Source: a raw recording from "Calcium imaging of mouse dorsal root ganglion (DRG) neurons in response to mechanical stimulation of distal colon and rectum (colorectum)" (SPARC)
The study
The authors keep mouse DRGs connected to the colorectum ex vivo, stimulate the colorectum by distension, mucosal shear and chemicals, and image the ganglia to characterise colorectal sensory neurons and where they lie.

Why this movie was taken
One of many recordings across ganglia, mice and stimuli, not selected for what it shows; it may be uneventful. L6 DRG, male mouse, 26.4 weeks, zymosan group. VGLUT2 sensory neurons express GCaMP6f (brighter when calcium rises); widefield. Stimulus, read from the file name: mucosal shear (fluid flow along the colorectal lining); onset times not recorded. Only a small share of the neurons serve the colon. Top: fluorescence as deposited, reduced in size. Bottom: same field, aligned, each spot's rise over its baseline relative to its surroundings (black none, white 4%), lightly smoothed; it hides field-wide changes, and focus shifts, movement or debris can light it up. Rings or crescents there during shifts are probably dust. 175 frames, about 35 s (timed from this mouse's other recordings), one in 12 kept, so brief events can be missed. Scale not recorded.

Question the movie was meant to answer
Do any neurons in this ganglion change calcium during mucosal shear, and if so, which and when?

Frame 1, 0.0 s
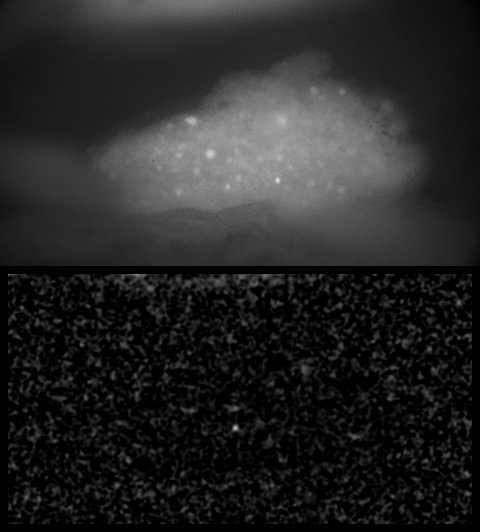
The L6 ganglion holds the cell bodies of sensory neurons whose axons run out to peripheral tissue and in toward the spinal cord. A minority of them innervate the colorectum. When fluid shear deforms the mucosa, mechanically gated channels in sensitive endings should depolarise them. Spikes that travel back and invade the soma open voltage-gated calcium channels, and GCaMP6f reports the calcium that enters. Intracolonic zymosan makes mice hypersensitive to colorectal distension (PMC3477568), so it may have lowered thresholds here, but one recording without a control cannot test that.

The ganglion appears mostly quiet now. Some somata stand out from the diffuse glow of out-of-focus tissue, but steady brightness alone could reflect high GCaMP expression, good focus, raised resting calcium or autofluorescence, so it does not show firing.

The one candidate is a compact spot, as wide as the smallest labelled somata and 3–4% above its baseline, in the central ganglion close to the brightest round neuron but not on it. It is probably a small neuron with calcium already raised, either spontaneously or because shear has begun; the onset is unknown. The weak crescents nearby are more likely dust than moving tissue. In this type of preparation somatic GCaMP6f usually returns to baseline within 1–2 s (PMC6513768), so a calcium transient here should fade on that scale while neighbouring cells stay unchanged.

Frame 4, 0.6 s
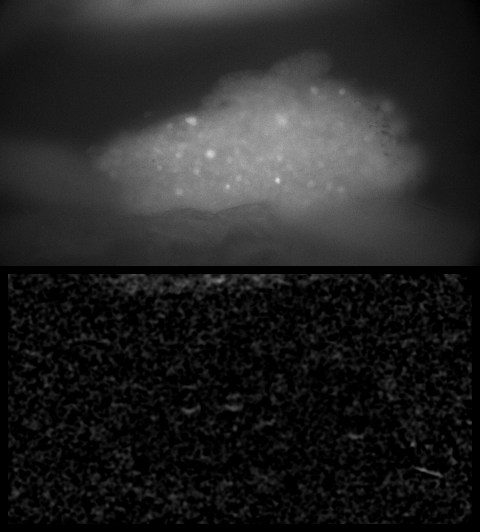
The candidate small neuron is clearing its calcium. Its signal falls smoothly from 3–4% above baseline at 0.0 s, is halved by about 0.4 s and has roughly a third left at 0.6 s, while the labelled somata around it hold their brightness. A graded fall confined to one spot fits the tail of a brief calcium rise that began before recording. Once firing stops, pumps and exchangers remove the calcium and GCaMP6f releases it. The pace suits the 1–2 s in which somatic GCaMP6f usually recovers in this kind of preparation, where a single spike typically adds about 3% (PMC6513768), so one or a few spikes could be enough. Bleaching is a poor explanation, because the tissue around the spot does not lose the same fraction. Because the rise was not captured, a passing particle cannot be ruled out from this interval alone. Nothing ties the signal to shear.

No other neuron turns on. The crescents stay in place as dust would, and the new thin streak beyond the ganglion's edge is not soma-shaped, so neither counts as a response.

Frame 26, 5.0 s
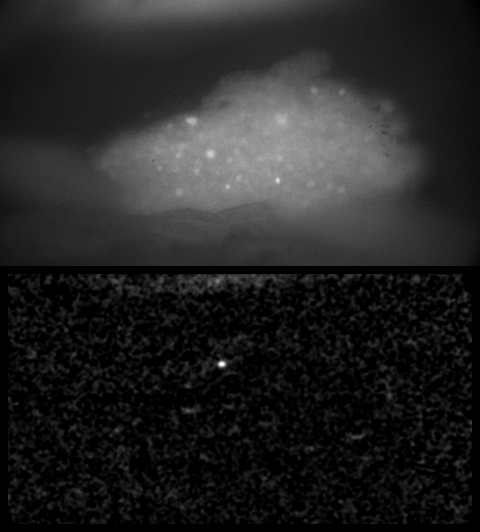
One small neuron near the ganglion's upper margin is probably raising its calcium, and this is the clearest candidate response so far. It is not the cell that faded at the start. The new signal builds from about 2.4 s, is clear by 3.6 s, peaks near 4.6 s at almost 9% above baseline and has just begun to fall at 5.0 s. A build-up over about two seconds suggests repeated spikes, each adding calcium faster than pumps remove it: in this type of preparation single spikes add about 3% and sum when they recur faster than every two seconds (PMC6513768).

The spot is compact and stays put, the tissue is almost motionless, and the same small area brightens in the fluorescence itself, all of which favour calcium over a tissue shift. A dark mark lies just beside it and does not move.

Another small neuron, near the lower margin, gives a brief event meanwhile: it jumps by about 4% within a fifth of a second at 1.6 s and has mostly decayed by 3 s, as one or a few spikes would produce.

Other labelled neurons stay steady. Such selectivity would fit sparse colonic afferents responding to shear, but spontaneous firing fits equally.

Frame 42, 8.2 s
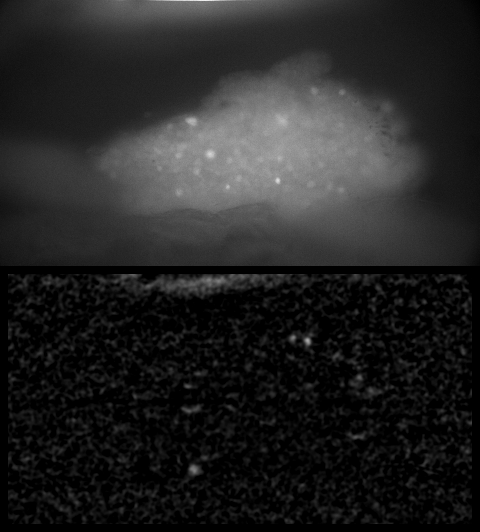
Two neurons in the upper ganglion probably start to fire together at 8.0–8.2 s, and they are the strongest candidates yet for stimulus-driven cells. Both rise by about 4% within two kept frames, and a soma beside the dark specks at the ganglion's far end rises more weakly with them. In this mouse's distension recording of the same field, these three cells rise with each of four pressure steps, so they are probably colonic afferents. The tissue, almost still until 7.6 s, starts to jitter at 7.8 s and bright tissue enters at the field's edge, so flow has perhaps just begun. Movement alone explains the spots poorly, because neighbouring ganglion sites stay flat.

The small neuron near the upper margin finishes clearing its calcium. Its signal falls to about a quarter of its peak by 6.2 s, rises again weakly at 6.6–7.0 s, as a few more spikes could do, and is almost gone by 8.2 s. The central neuron lit at 0.0 s brightens briefly near 5.3 s.

A broader site at the lower margin rises by about 2% from 6.6 to 8.2 s. It may be another neuron, and it starts before the jitter, although it lies beside the folded tissue edge.

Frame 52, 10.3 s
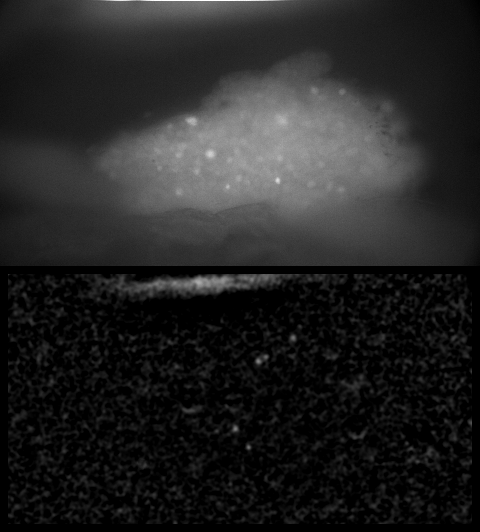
Several small neurons fire in close succession, soon after the tissue begins to jitter. The two upper neurons that switched on together at 8.0–8.2 s both weaken by 8.9 s. One then rises again to 6–7% near 9.5 s and declines by 10.3 s, while its neighbour shows a smaller second rise at 9.7 s and is back to baseline by 10.3 s. The weak soma beside the dark specks also subsides after 9.9 s. These cells rise with distension in this mouse's distension recording, so a short response to the start of flow, either to shear or to accompanying pressure, is a plausible cause.

Other cells join. One of a nearby close-set pair climbs from about 8.8 s, and its partner jumps abruptly at 9.7–9.9 s. A lower neuron fires at 9.3–10.1 s where one fired at 1.6 s, and the central neuron lit at 0.0 s rises again to about 3% at 10.1 s, with a weak site below it. The lower-margin candidate fades over the interval.

Repeats at fixed places favour neurons over drifting particles. Movement may shape weak signals, and the cells that were already firing earlier could be spontaneously active.

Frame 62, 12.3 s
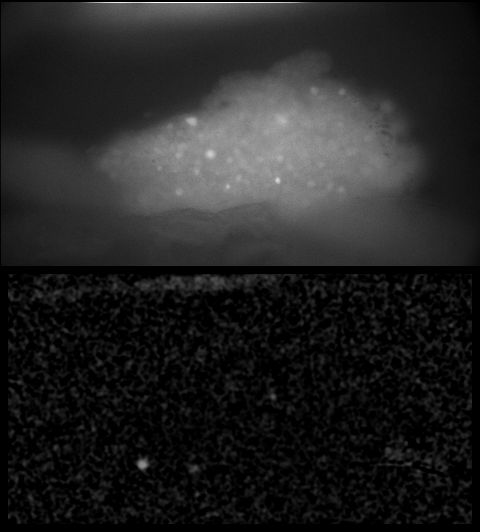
One neuron near the lower margin, toward one end of the ganglion, is probably raising and then holding its calcium. Its signal begins near 10.3 s, strengthens to about 3.5% by 11 s and stays there to 12.3 s. A rise over about a second and then a plateau would fit repeated spiking that balances calcium entry against extrusion. The brightening is a round, soma-sized patch in the fluorescence itself, wider than the earlier compact spots, which fits a cell body better than a particle.

The earlier candidates clear their calcium: the upper neuron falls to baseline by about 11 s, one of the close-set pair by a similar time, and the rest by about 11.5 s. Falls spread over roughly half a second to two seconds fit the 1–2 s recovery usual for somatic GCaMP6f in this kind of preparation (PMC6513768).

At 12.3 s the edge tissue's signal collapses as the preparation shifts. Two weak signals are then present, one in the upper-central ganglion and one where the broad lower-margin site rose at 7–9 s. They may be cells beginning to fire, but they are too faint to separate from movement. The strong neuron survives the shift, though nothing ties it to shear.

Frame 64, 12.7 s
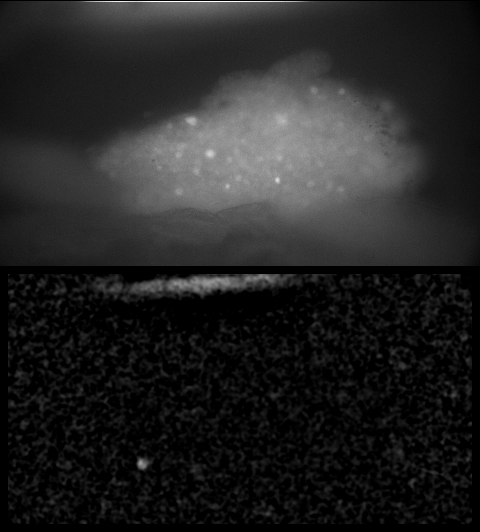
The neuron near the lower margin is probably still holding its calcium up, since its signal stays fixed and about equally strong, near 3%, from 12.3 to 12.7 s. It has now been raised for about two seconds, longer than a single spike's transient usually lasts in this kind of preparation (PMC6513768). That fits continued spiking, or slow clearance after a burst. The signal also holds steady while the tissue at the field's edge brightens again, so the same motion is unlikely to be producing both, and its soma-sized outline in the fluorescence argues against a resting particle.

The two weak signals of 12.3 s, one upper-central and one near the lower fold, each lose about a third of their strength by 12.7 s without vanishing. Small focus or alignment changes as the edge tissue returns could do this, and so could faint firing, so neither is decided here. The patch at the ganglion's opposite end fades and is more likely movement. Any clear activity is limited to one cell, and its link to shear stays unproven.

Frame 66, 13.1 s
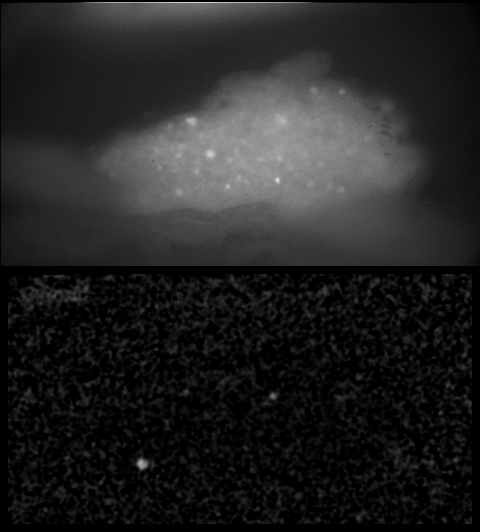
The neuron near the lower margin is probably still keeping its calcium raised. Its signal stays in place and is at least as strong at 13.1 s, at 3–4% above baseline, with no sign of clearance more than two seconds after it rose. Continued spiking could balance extrusion, or clearance could simply be slow. The signal also survives a second collapse of the edge tissue's signal between 12.9 and 13.1 s, which further separates it from that motion.

The upper-central site close to a blurred bright soma, which was weak at 12.3 s and weaker at 12.7 s, now strengthens: it is faint at 12.9 s and clear, near 3%, by 13.1 s. It begins to recover before the edge signal collapses and stays at one place, so it is probably a neuron starting to fire. However, the field shifts slightly at 13.1 s, and a fainter spot then appears beside another bright soma, as imperfect alignment could produce. Neither neuron can yet be linked to shear.

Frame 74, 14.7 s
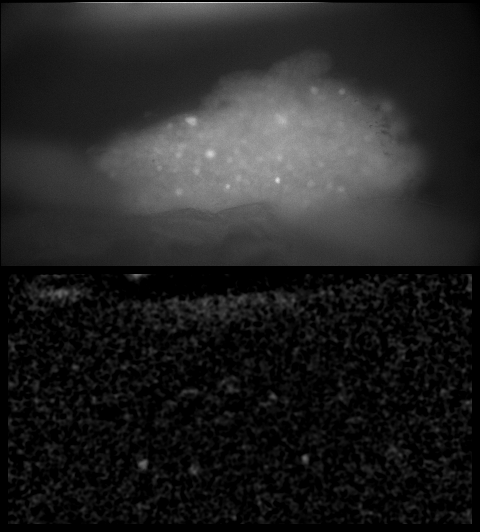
The neuron near the lower margin is probably clearing its calcium. Its signal stays strong until 13.3 s, then weakens gradually in place to roughly two thirds by 14.7 s. A decline over more than a second fits extrusion after spiking slows or stops. A slow focus change could do the same, but the soma-sized patch also dims in the fluorescence itself.

The upper-central candidate fluctuates rather than ending: it stays raised to 14.1 s, halves by 14.5 s and begins to recover at 14.7 s. A low, irregular firing rate could produce this, as could small focus changes.

A small neuron in the lower ganglion fires a brief burst. It is near baseline at 13.7 s, distinct by 14.1 s, peaks at 14.3 s and is fading by 14.7 s, at the place that lit at 1.6 and 9.5 s. Fast rise, slower fall and return to one site are what one or a few spikes in the same cell would give. The broader site near the lower fold also starts to rise again.

Motion bands return beyond the ganglion at 13.9 s and strengthen by 14.5 s, so fainter marks are not reliable. The cells do not change together, and none can be tied to shear.

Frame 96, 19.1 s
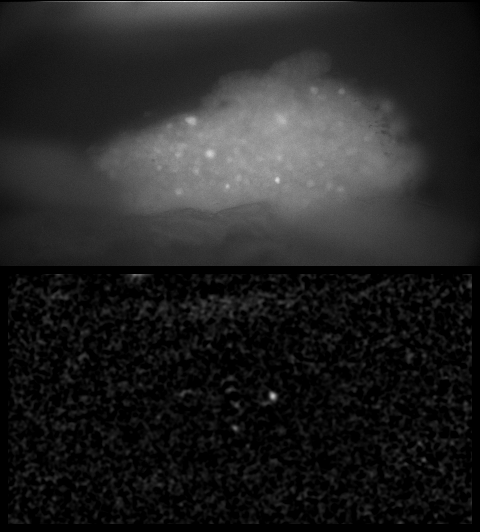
The upper-central neuron beside the blurred soma is probably firing repeatedly, now the best-sustained signal in its area. It climbs from a trace at 14.7 s to 4–6% above baseline by 16–18 s, dips at 18.3 s and is strong again at 19.1 s. Renewed spiking could restore calcium as extrusion removes it.

Two central neurons follow. The lower one, where the signal of 0.0 and 10.1 s lay, rises from 15.5 s to about 5–6% at 16.7 s, then dips, peaks again near 17.9 s and wanes with a small rebound at 19.1 s. The one above it rises abruptly at 16.5–16.9 s, peaks at 17.1 s and decays over about two seconds. Their offset courses suggest separate bursts in two cells, and return to a fixed place argues against a particle.

The small lower-ganglion neuron fires again, peaking at 16.5–16.7 s. The broader site by the lower fold, raised at 15 s, clears by about 17.5 s. So does the lower-margin neuron, apart from a small rise at 18.3–18.7 s.

The motion bands wax and wane without a common course in these cells. Nothing links the signals to shear.

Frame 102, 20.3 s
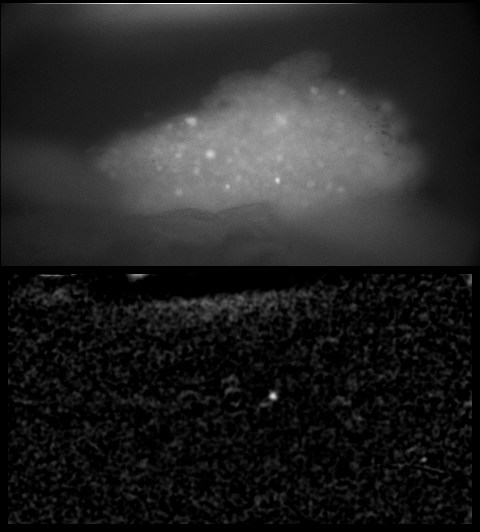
The upper-central neuron beside the blurred soma is probably still holding its calcium up, as its signal stays fixed and distinct from 19.1 to 20.3 s, about five seconds after it became strong. Intermittent spiking could keep replacing the calcium that pumps remove. A faint brightening at the same place in the fluorescence supports a cell, and no movement of the tissue matches so long a rise.

The signal weakens at 19.9 s and recovers by 20.1–20.3 s as the tissue movement at the field's edge subsides and returns. So quick a recovery may reflect a small focus or alignment change, so the dip at 18.3 s is weaker evidence for renewed spiking than I suggested.

The two central neurons finish clearing their calcium. The lower fades from 19.5 s and is lost by about 20.1 s, and the faint remnant above it reaches baseline at 19.9 s and shows only a trace at 20.3 s. Faint marks toward the ganglion's opposite end appear mainly with the movement and are not reliable responses. The lower-margin neuron shows a first weak return at 19.9–20.3 s. One neuron is clearly active, with no demonstrated link to shear.

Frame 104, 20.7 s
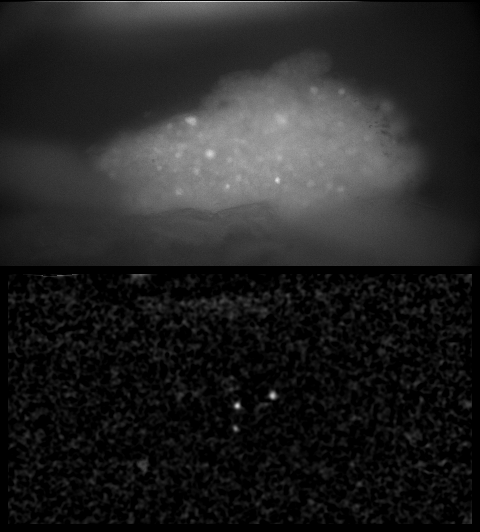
Two small neurons in the central ganglion, near the brightest round soma, probably start a second burst. They lie at the places that fired between 15.5 and 19 s. The upper one is only a trace at 20.3 s, weak at 20.5 s and strong, near 5%, by 20.7 s. The lower one follows at 20.7 s and is weaker. A rise over about 0.4 s fits calcium entry during a short train of spikes. Both emerge just as the edge movement subsides, so a small focus change remains possible, but their return to the same two places is better explained by two cells that fire intermittently than by particles.

Their earlier bursts also overlapped, so the two may share an input or be excited by the same local change, although coincidence is not excluded.

The upper-central neuron keeps its signal as that movement fades, which argues against motion as its source and fits sustained calcium. The marks at the ganglion's opposite end vanish by 20.5 s, supporting their dismissal as artefact. The lower-margin neuron is still only faintly raised. A sparse pattern like this could arise from shear or from spontaneous firing.

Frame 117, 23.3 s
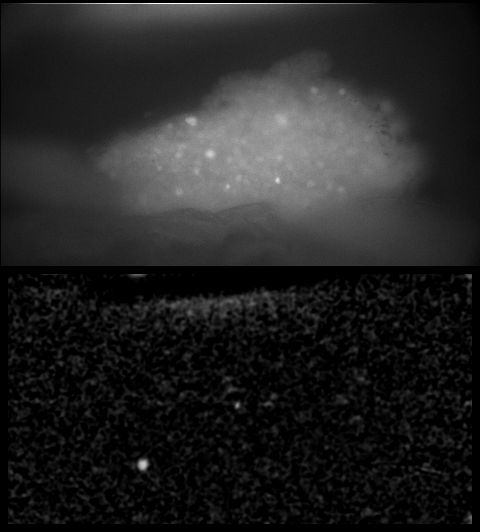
One neuron near the lower margin is probably in a second main calcium episode. It is the same place that rose near 10.3 s and had cleared by 17.5 s. Its signal is weak at 20.7 s, strong by 21.5 s and sustained to 23.3 s, as repeated spiking would produce. It holds steady while the edge movement waxes and wanes, and a soma-sized patch brightens with it in the fluorescence, so a neuron is more likely than a particle.

The two central neurons peak and then begin to clear. The lower is highest at 21.3–21.5 s, rebounds briefly at 22.3 s and is almost gone by 23.1 s. The upper stays near 6% to about 22.3 s and falls to about half by 23.3 s. Decay in place over a second or more supports bursts in separate cells.

The small lower-ganglion neuron fires once more: it appears at 21.5 s, reaches about 4% at 21.9 s and is nearly gone a second later.

The upper-central neuron's signal drops by 21.9 s and partly returns at 22.3–22.7 s, so its sustained calcium is ending irregularly. Without stimulus timing, even the lower-margin recurrence cannot be tied to shear.

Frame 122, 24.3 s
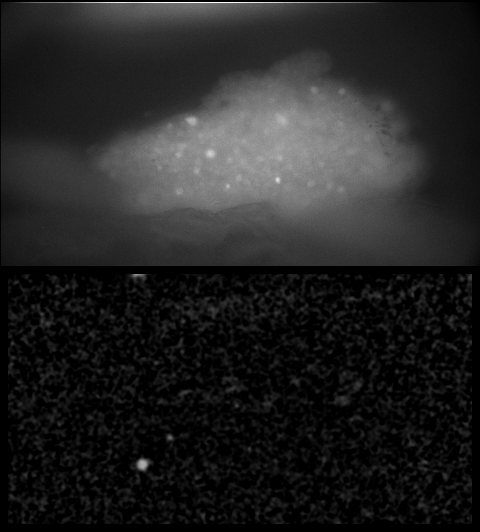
The neuron near the lower margin is probably still holding its calcium up in its second episode, now nearly three seconds after its signal became strong. Its signal stays fixed near 4% and only softens slightly by 24.1–24.3 s, which could be the start of clearance, though so small a change is uncertain. It survives the collapse of the edge tissue's signal at 24.3 s, so that motion is again a poor explanation.

A weaker candidate lies a short distance deeper into the ganglion. It has been faintly raised since about 22.7–23.1 s, steps up between 23.7 and 23.9 s to about 3–4%, and is slightly fainter by 24.3 s. It may be a small neuron firing a few spikes, the step being a further spike on an unfinished decay.

The upper central neuron's calcium is down to a remnant by 24.3 s, as expected if extrusion returns it to baseline. The lower one flickers back at 23.5–23.9 s to about 2% and fades again, perhaps a single spike or noise. Activity in this interval remains sparse and unsynchronised.

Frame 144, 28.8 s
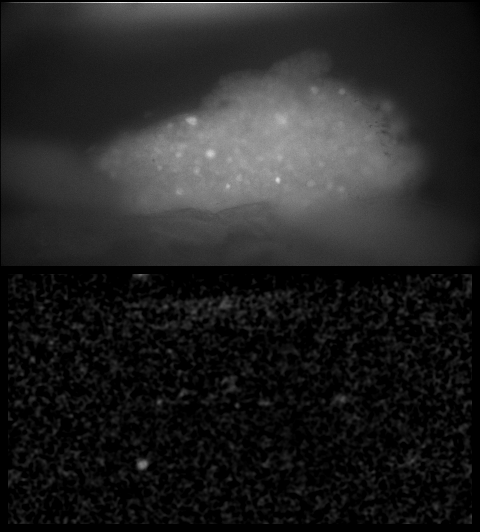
The neuron near the lower margin probably spikes again and then begins to clear its calcium. Its signal brightens from 24.3 s to a peak of about 5% at 25.1 s, stays close to that level, at 4–5%, until 28.0 s, then falls by about a third within half a second and is clearly dimmer at 28.8 s. The softening at 24.3 s was therefore not the start of lasting clearance, as I had suggested it could be. A rebound and a plateau of almost three seconds need continued calcium entry, probably from repeated spikes; the later fall suggests that firing slowed and extrusion won. Its soma-sized outline brightens in the fluorescence too, although a small focus change could have sharpened the drop at 28 s.

The weak candidate deeper in the ganglion is gone by 25.1 s, so it was at most a brief burst. The upper of the two central neurons shows a weak rise, about 2%, near 28.2 s, too small to call firing with confidence. Streaks beyond the ganglion's opposite end come and go with movement, while the lower-margin signal follows its own course. One cell dominates, and its tie to shear remains unproven.

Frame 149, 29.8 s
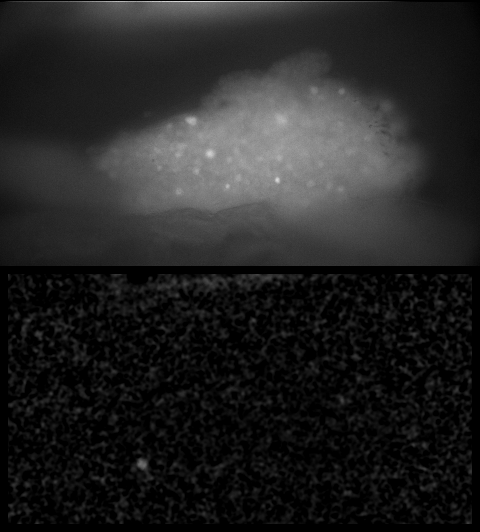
The neuron near the lower margin is probably still clearing calcium from its latest burst. Its signal stays fixed and round but dims slightly from 28.8 to 29.8 s, continuing more slowly after the sharper fall just past 28 s, and still sits 2–3% above its baseline. With no clear rebound yet, extrusion appears to be outpacing any remaining calcium entry. A quick fall followed by a slow tail fits a somatic transient, though gradual focus drift would look much the same.

The edge tissue's signal disappears at 29.0–29.2 s, returns at 29.4–29.6 s and shifts by 29.8 s, while the neuron's signal simply drifts down, so that motion again explains it poorly. The faint central marks of 28.8 s, one of them at the upper central neuron, fade over the same second and are too weak to assign to firing or to movement.

No new neuron convincingly turns on. One fading cell is not evidence of shear-driven recruitment.

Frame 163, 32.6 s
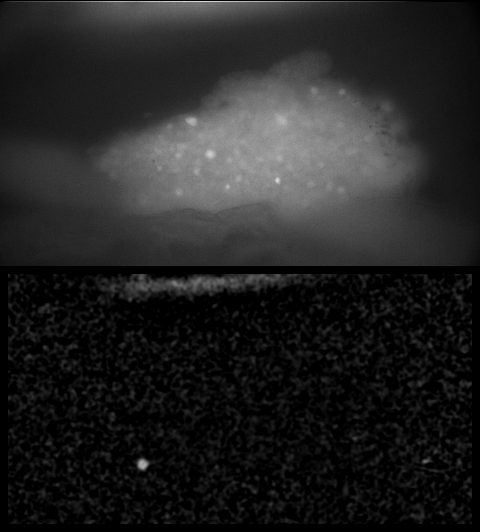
The neuron near the lower margin is probably firing again, so calcium entry once more outpaces extrusion. Its spot, still dim at 29.8 s, brightens in place through 30.2 and 30.8 s, peaks around 31.2 s and softens only slightly by 32.6 s. A rise over about a second followed by a slower fall repeats the pattern of its earlier episodes, as intermittent bursts of spikes would produce. The decline at 29.8 s was therefore a pause between bursts rather than the end of activity.

The edge tissue's signal returns as this rise begins, so a focus change could contribute. However, that signal keeps strengthening to 32.6 s while the neuron's eases, and the streaks beyond the ganglion's opposite end flare at 30.8 s and vanish by 31.2 s without disturbing it.

No other neuron joins in. Repeated bursts in a single cell could be spontaneous discharge or a response to continuing shear, and without stimulus timing neither can be preferred.

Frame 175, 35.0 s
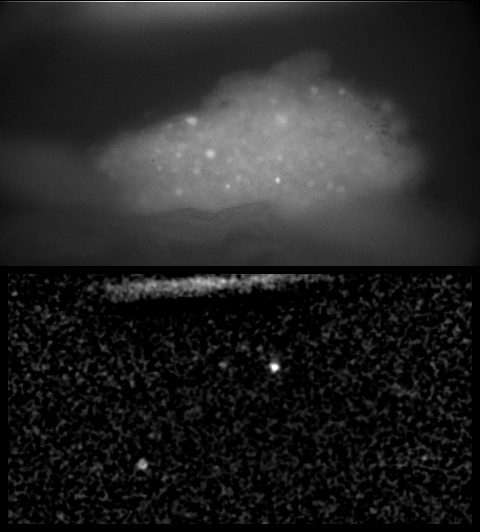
A neuron in the upper-central ganglion, near the blurred bright soma, is probably starting to fire. Its signal is absent at 33.2 s, faint at 33.8 s, clear by 34.2 s and still at its highest, about 8%, at 35.0 s, a build-up over more than a second that fits repeated spikes adding calcium faster than it is extruded. It lies on the other side of the blurred soma from the cell active there from about 13 to 21 s, so it is a different neuron. The edge tissue's signal changes little during this rise, the same place brightens in the fluorescence, and it was also raised for much of another recording of this ganglion, all of which make a particle unlikely.

The neuron near the upper margin that fired at 3–8 s probably begins to fire again: a faint signal returns at its place from 34.4 s and reaches about 2% at 35.0 s, though it is only just above the noise.

The lower-margin neuron clears part of its calcium to about 34 s, then rises slightly again.

The recording ends with two clearly raised neurons and a possible third. Without stimulus timing, none can be assigned to shear rather than spontaneous firing.

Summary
The DRG somata report activity in distant axons: spikes that invade a VGLUT2 soma open calcium channels, GCaMP6f brightens, and extrusion then restores baseline. Most labelled somata stayed steady for 35 s, while about a dozen small sites rose by 2–9%. An upper-margin neuron rose from 2.4 to 4.6 s and cleared by about 8 s. At 7.8 s the almost motionless tissue began to jitter, and at 8.0–8.2 s two upper neurons switched on together, with a weaker soma beside the dark specks; all subsided by about 11 s. Other sites joined near 10 s. A lower-margin neuron rose from 10.3 s and cleared by 17.5 s, rose again near 21 s, held to 28 s, rose from 30 s and was still raised at 35.0 s. Two central neurons fired in overlapping bursts near 16–19 and 21–24 s, and a lower-ganglion neuron gave brief events at 1.6, 9.5, 14.3, 16.6 and 21.9 s. An upper-central neuron was raised from about 12 to 23 s; a different one rose at 34–35 s.

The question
Yes, some neurons very probably change calcium, but none is proven to respond to shear. The best candidates are the upper pair at 8–10.5 s, with the soma by the specks. They switch on as movement begins, perhaps at flow onset, and in this mouse's distension recording of the same field the same three cells rise with each of four pressure steps, which marks them as probable colonic afferents. Of the pair, one member also fired as movement began in another shear recording of this field. Afferents sensitive to both stimuli are a known class (PMC6513768), but pressure accompanying the flow could also have driven them. The lower-margin neuron is the most sustained signal, but it was silent in the other shear and distension recordings of the same field, so its tie to shear is weak. The upper-margin and lower-ganglion neurons fired before any movement and also in other recordings, which suggests spontaneous firing. The brightening is visible in the fluorescence at the main sites, so particles are unlikely. Onset times or a no-flow control are still needed.

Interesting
1. The lower-margin neuron rises about every 10 s (near 10, 21 and 30 s). It could be discharging in bursts intrinsically, or following contractions of the colon. I am fairly sure the signal recurs, but three episodes do not establish a rhythm. Test: record colon pressure or video alongside calcium, with flow on and off, then block spikes with tetrodotoxin or lidocaine on the nerve. Lidocaine has been used this way to expose spontaneous DRG activity in vivo (PMC11017743).

2. The response of the distension-sensitive cells lasts only 2–3 s although the tissue keeps jittering. They may adapt quickly, or sense a pressure rise at flow onset rather than shear itself. Confidence is moderate for the cells' identity and low for the cause. Test: log flow and intraluminal pressure, and vary flow at constant pressure.

3. The brightest somata show no clear transients (none above 2%), so resting brightness may reflect expression or autofluorescence more than activity. I am fairly sure of the observation, not the cause. Test: apply potassium chloride at the end to check responsiveness, and retrogradely label colonic neurons.

